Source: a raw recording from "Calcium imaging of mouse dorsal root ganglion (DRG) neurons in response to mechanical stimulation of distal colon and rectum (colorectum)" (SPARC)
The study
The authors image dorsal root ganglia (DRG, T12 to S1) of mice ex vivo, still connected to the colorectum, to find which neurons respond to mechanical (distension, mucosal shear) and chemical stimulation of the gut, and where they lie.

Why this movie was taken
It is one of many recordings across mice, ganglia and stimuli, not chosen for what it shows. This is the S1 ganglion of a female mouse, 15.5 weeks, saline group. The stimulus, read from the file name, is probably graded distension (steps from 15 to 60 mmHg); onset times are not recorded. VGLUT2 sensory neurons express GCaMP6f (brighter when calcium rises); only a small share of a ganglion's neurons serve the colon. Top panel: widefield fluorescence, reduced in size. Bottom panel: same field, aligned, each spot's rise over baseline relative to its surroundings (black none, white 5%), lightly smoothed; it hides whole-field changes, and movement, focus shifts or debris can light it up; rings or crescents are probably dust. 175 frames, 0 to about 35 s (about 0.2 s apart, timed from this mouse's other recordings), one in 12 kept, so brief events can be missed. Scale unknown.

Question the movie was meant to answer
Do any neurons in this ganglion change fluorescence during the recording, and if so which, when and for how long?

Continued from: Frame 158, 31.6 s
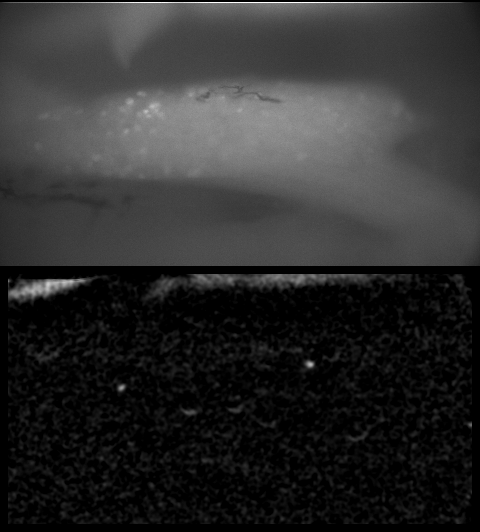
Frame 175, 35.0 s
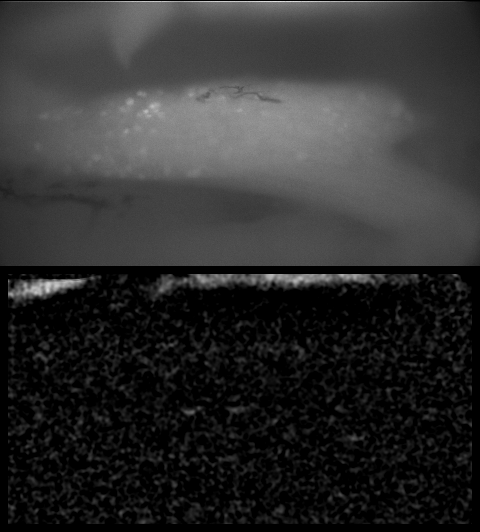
The ganglion is returning to rest as the recording ends. The neuron toward the opposite end peaks at 31.8 s, is dimmer at 32.2 s and nearly gone by 32.8 s while the crescents hold steady, so it fired one short volley and cleared its calcium within about a second. The remaining dense-cluster neuron holds 2 to 3% through 32.8 s, rises to nearly 4% near 33.4 s and then declines. A further burst fits this best. It is still about 1% over baseline at 35.0 s, where coarser flicker hides it in the change map, so it has not fully recovered.

Overall, about seven neurons changed. The mid-ganglion cell and, more weakly, the cell near the soma-rich tip followed the four displacements, which probably mark rising distension steps; two fainter sites may have done so too. The soma-rich, margin, opposite-end and two cluster cells fired on their own schedules, for over 23 s, for about 12 s including a slow decay, in short bursts, and in transients or a late plateau.

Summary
S1 sensory neurons carry signals from the periphery to the spinal cord. When spikes invade a soma, calcium enters and GCaMP6f brightens; pumps and exchangers then restore rest. Here most of the ganglion stayed quiet while about seven neurons changed. The ganglion itself was displaced four times, by a growing amount, from about 5.4, 11.9, 18.4 and 25.0 s for some 5 s each. This matches the 15, 30, 45 and 60 mmHg, 5 s steps of the group's protocol (PMC6513768), so the displacements probably mark distension. The mid-ganglion neuron rose with each (about 2.5, 5, 4 to 5 and 3%) and decayed on release. A neuron near the soma-rich tip rose more with each later step, to nearly 4%. Others kept their own time: the soma-rich neuron from 3.8 to about 27.5 s, the margin neuron from 16.5 s to a 9% peak near 20.5 s and baseline by about 28.6 s, the opposite-end neuron in eight bursts between 13 and 32 s, and two cluster neurons, one in transients at 6 and 20 s and from 26.8 to about 31 s, the other weakly at 21 to 23 s and from 29.0 s to the end.

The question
Yes, neurons change fluorescence, and the raw fluorescence confirms it. Firmest are the margin, opposite-end, mid-ganglion, soma-rich and two cluster neurons, all rounded somata that change while the tissue is still. The tip neuron is probable, because it keeps rising under constant displacement. Two faint sites, one beside a dust ring and one deeper in the ganglion, are uncertain. If the displacements mark pressure, the mid-ganglion and tip neurons are the likely distension responders. In a second distension recording of this ganglion, with the same four displacements, both again follow the steps, whereas the margin neuron is silent and the opposite-end neuron bursts at other times. Its shear recording lacks the four displacements. The soma-rich neuron began over a second before the first step, so it and the other unlocked cells are probably spontaneous or driven by something else. The pressures themselves are inferred.

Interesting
1. The two likely responders changed differently with step. The mid-ganglion neuron responded from the lowest step, yet its fourth response lasted only about two of five seconds, whereas the tip neuron's grew. They may be a low-threshold afferent that adapts or fails at high pressure and a pressure-graded one. Moderately sure of the pattern, not the cause, since defocus could trim a response. Recorded pressure, randomised step order and single-unit recording would test it.

2. Both responders also brightened in this ganglion's mucosal shear recording. That resembles muscular-mucosal afferents, which the earlier study found in L6 but not in S1 (PMC6513768). Flow might instead stretch the wall, as the smaller displacements there suggest. Low to moderate confidence. Mucosal stroking without pressure change, and retrograde colon tracing, would separate these.

3. Much of the activity ignored the steps, including a soma active for over 23 s and one bursting every two to four seconds. It could be spontaneous, from injury during dissection, or serve other targets. Two adjacent cluster neurons overlapped but started and ended apart, so coupling is only a possibility. Blocking conduction in the nerve between gut and ganglion, as lidocaine has been used in vivo (PMC11017743), would show whether the spikes start peripherally.

